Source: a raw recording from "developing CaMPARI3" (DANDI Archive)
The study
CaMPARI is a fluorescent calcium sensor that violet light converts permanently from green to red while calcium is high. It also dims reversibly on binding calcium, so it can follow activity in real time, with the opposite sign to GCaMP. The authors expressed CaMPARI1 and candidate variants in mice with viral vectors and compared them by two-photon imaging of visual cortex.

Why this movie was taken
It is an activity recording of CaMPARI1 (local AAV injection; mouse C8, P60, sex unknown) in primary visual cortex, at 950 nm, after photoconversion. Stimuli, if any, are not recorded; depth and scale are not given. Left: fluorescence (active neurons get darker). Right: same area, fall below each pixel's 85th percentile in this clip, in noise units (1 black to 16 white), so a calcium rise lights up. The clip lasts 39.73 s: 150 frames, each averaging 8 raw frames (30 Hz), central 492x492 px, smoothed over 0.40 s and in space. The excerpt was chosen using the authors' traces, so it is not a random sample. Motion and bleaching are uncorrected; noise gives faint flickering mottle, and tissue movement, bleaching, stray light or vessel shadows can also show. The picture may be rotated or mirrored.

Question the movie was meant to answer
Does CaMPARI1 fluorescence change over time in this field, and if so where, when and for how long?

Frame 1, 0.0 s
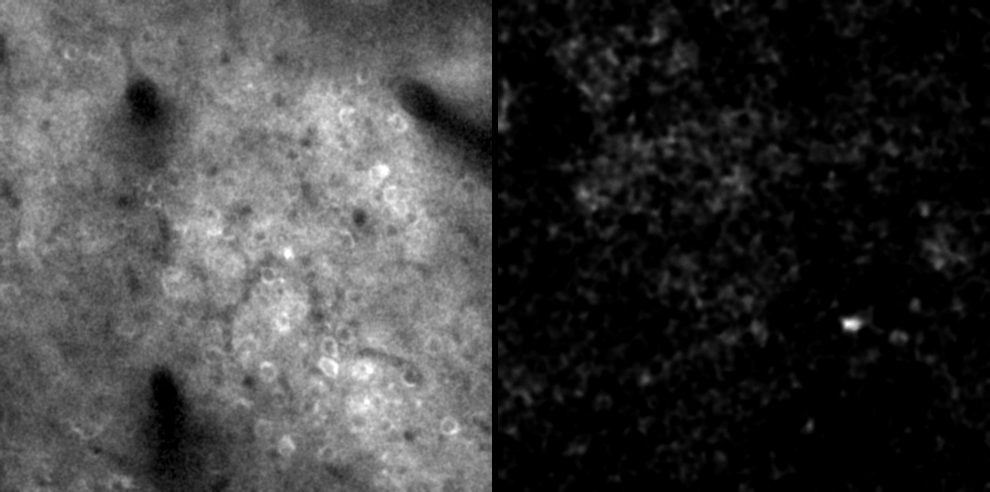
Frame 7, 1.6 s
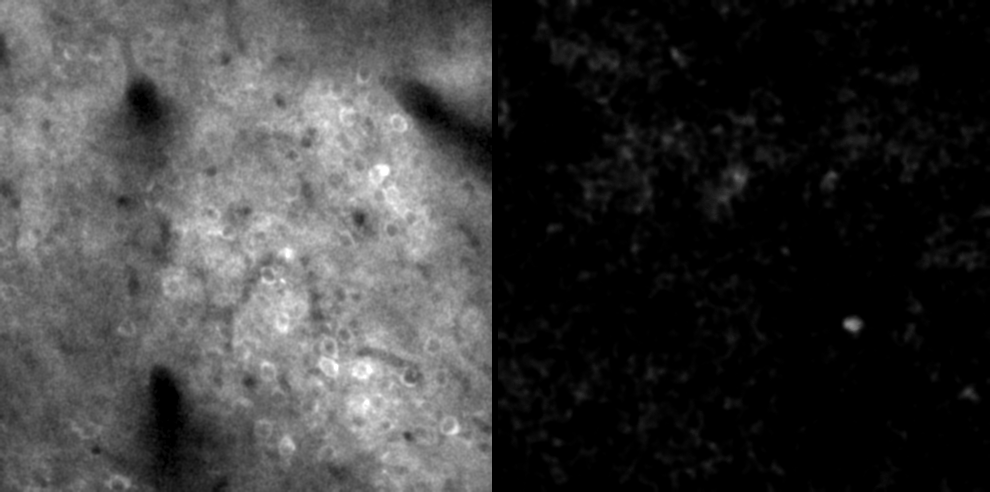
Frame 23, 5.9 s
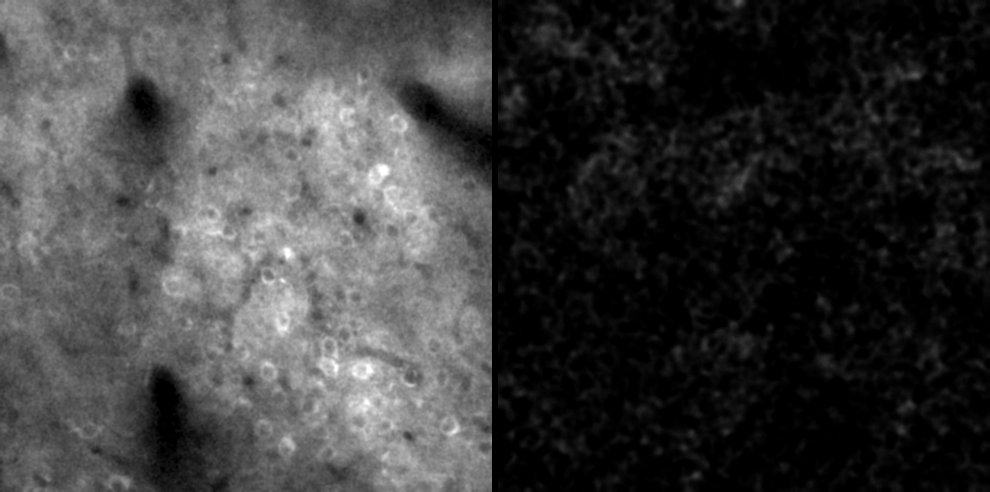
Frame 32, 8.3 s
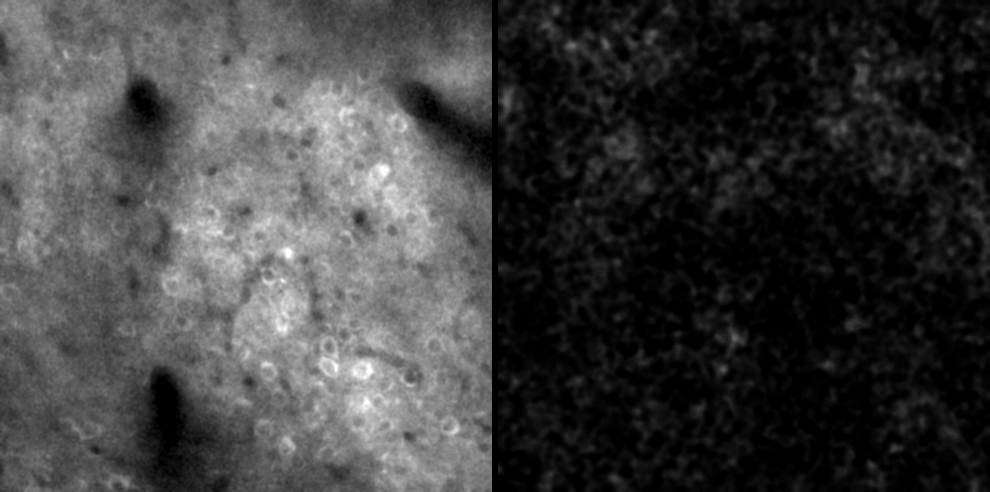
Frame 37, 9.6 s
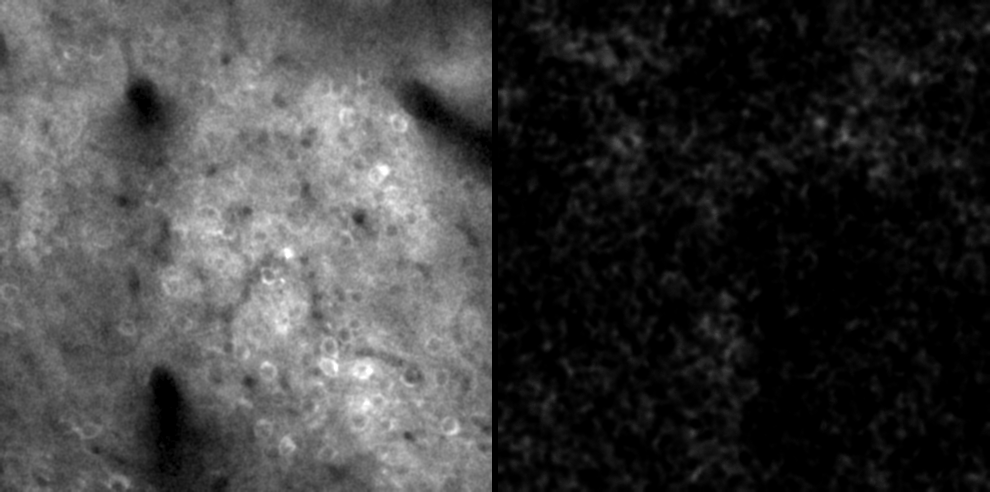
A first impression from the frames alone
A small set of sites has calcium-like events about every 12.3 s. Seen in the frames: the recurrent site is deepest at 12.5, 24.8 and 37.1 s. It is already dim at 0 s, where that spacing predicts another trough at about 0.2 s. The tip cell dims near 11.2, 23.7 and 36.8 s, and the filled-cell site near 0.3, 11.7, 25 and 38 s. Inference: a shared periodic drive, most simply an unlogged stimulus with a cycle near 12 s. Known from other work: slow cortical rhythms and arteriolar vasomotion near 0.1 Hz can have similar periods. The recurrent site is flattened and lies beside a vessel, so vasomotion deserves a test. Against vasomotion, the fall of up to 18% is compact rather than line-shaped, and the tip cell's ring vanishes and returns as a soma should. Four cycles are few and the clip was chosen for activity.

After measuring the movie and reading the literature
Few cells dim together after likely 12-second stimulus
Five of 21 active spots in one field of mouse visual cortex dimmed in step on three successive cycles of about 12 seconds; timing shared with other recordings points to an unlogged visual stimulus, and these spots dimmed after its presumed end rather than during it.

The cause cannot be tested here: there is no stimulus log, dark recording or inert label. This clip alone also does not prove a fixed period: with edge events removed the periodicity test gives p=0.15, and onset intervals run from 11.5 to 13 s.

The dips themselves are seen. The recurrent spot is a small ring-shaped cell that loses 17%, 18% and 12% of its fluorescence at 12.5, 24.8 and 37.1 s; the tip cell loses up to 26%. Five of 21 sites fall together in all three cycles (p=0.003 if sites are independent, p=0.043 keeping their synchrony). They are effectively one train of three joint events.

The case for a stimulus comes from other recordings. Across six movies and four mice, whole-field dimming shares a phase when timed from each recording's start, with a best common period of 11.94 s (p=0.0035; it survives leaving out any mouse). Four of the five other movies show the cycle clearly, and in five movies 15 of 20 steepest falls lie near 8.3 s of a 12 s cycle. The C5 movie does not fit (0 of 3), and the four unlabelled CaMPARI1 movies alone reach only p=0.11 over all periods. An internal rhythm should not know when recording began. Earlier CaMPARI work used 4 s of grating and 8 s of blank, so I infer 8 s gray, then 4 s grating.

Vasomotion is unlikely for the cells: the signal is soma-sized, and the thin vessel's width modulation (1-4%) is below what an injected 10% change gives (6-7%). Blood absorption may still contribute to the whole-field signal.

The highlighted cells fall mainly 1.4-3.2 s after the inferred grating ends, while (345,117) falls at onset. I chose this window after seeing the data; scanning all windows gives the p values above. None of three other CaMPARI1 movies repeats it, including one from the same mouse. The most active sites of 15977370 instead fall around grating time (9 of 57, p=0.06).

Averaging eight frames and 0.4 s smoothing cannot create a 12 s cycle. Choosing a 40 s excerpt for its largest dip can favour a striking site, and three cycles can look regular by chance; the 85th-percentile display affects only the right panel, and I measured the left. The nearest paper opened is PMC6202339, which has this stimulus cycle in V1. What is left as new is only the after-grating timing of five sites in one field. Unresolved: 321 s of recording holds 26.8 cycles of 12 s but 40 of 8 s. A stimulus log for the full recording would settle it.

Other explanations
1. Spontaneous slow population events (light anaesthesia, arousal): ~10% for the 12 s whole-field cycle, ~30% for the highlighted sites. For: the sites are synchronous, jitter by over 1 s, and the synchrony-preserving null is only p=0.043. Against: whole-field phase is locked to recording start across mice.
2. Chance regularity in a clip picked for activity: ~10-15% for the three-cycle pattern. For: edge-free period test p=0.15; three cycles only. Against: a check count test.
3. Vasomotion or vessel shadow at the recurrent site: ~3%. Against: soma-sized spots far from vessels; the thin vessel's 12.3 s width component is 0.9, 4.2 and 1.5% at three places, while an injected 10% width oscillation raises it to 5.8, 7.3 and 5.8%, so the measure works for about 10% changes but not smaller ones. For: the width correlates -0.29 to -0.34 with the cell. A contribution of blood absorption to the WHOLE-FIELD signal is not excluded.
4. Motion, focus, bleaching, splicing: <2%.
5. Delayed evoked or rebound response versus true OFF response: not separable without the stimulus log.

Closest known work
Nearest: PMC6202339 (opened, Methods read): CaMPARI2 in lightly anaesthetised mouse V1, 950 nm, 30 Hz, 4 s drifting grating + 8 s blank. Same: cycle length and sensor sign. Differs: CaMPARI2; the passages read do not mention post-grating cells.
PMC9871923 (opened, Methods read): CaMPARI1 versus CaMPARI2 in V1, 950 nm, 30 Hz, 4 s grating + 4 or 8 s gray. Same: sensor and set-up. Differs: response is scored only in the 4 s grating window.
PMC10570384 (opened at passages): 4 s grating + 8 s gray for photoconversion; jGCaMP7s with 4 + 4 s. Differs in readout.
PMC4537103 (opened at passages): grating flashes in awake V1 evoke a late response starting hundreds of ms later and lasting about 2 s. Same: delayed activity after a grating. Differs: brief flash, awake, shorter delay.
PMC9072422 (not opened; abstract opening only): ON/OFF domains in mouse V1.
Left as new: only the after-stimulus timing of five sites in one field.

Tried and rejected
Edge-inclusive phase test: biased by events at clip ends. Common 12.3 s clock: phase coherence 0.47, versus 0.92 at 12.0 s. Common 8 s clock, predicted by recording length: p=0.87 for six movies; it reached p=0.036 only when C5 was left out, with a statistic far below that at 12 s (0.091 against 0.44). Site-level detection in 15977356 (1,288 events, noise) and 15977578 (enlarged crop): uninformative. Grating-locked reading of the recurrent site: mean dip 2.8% in the inferred late grating window against 10.7% at 1-5 s; a smaller fall at 18.4 s (phase 9.4 s) does fall inside a grating. Site counts in 15977328 and 15977330 are not above their nulls (3 of 33, 3 of 38; p 0.09-0.52). Literature searches for prolonged post-grating V1 activity gave no direct match.

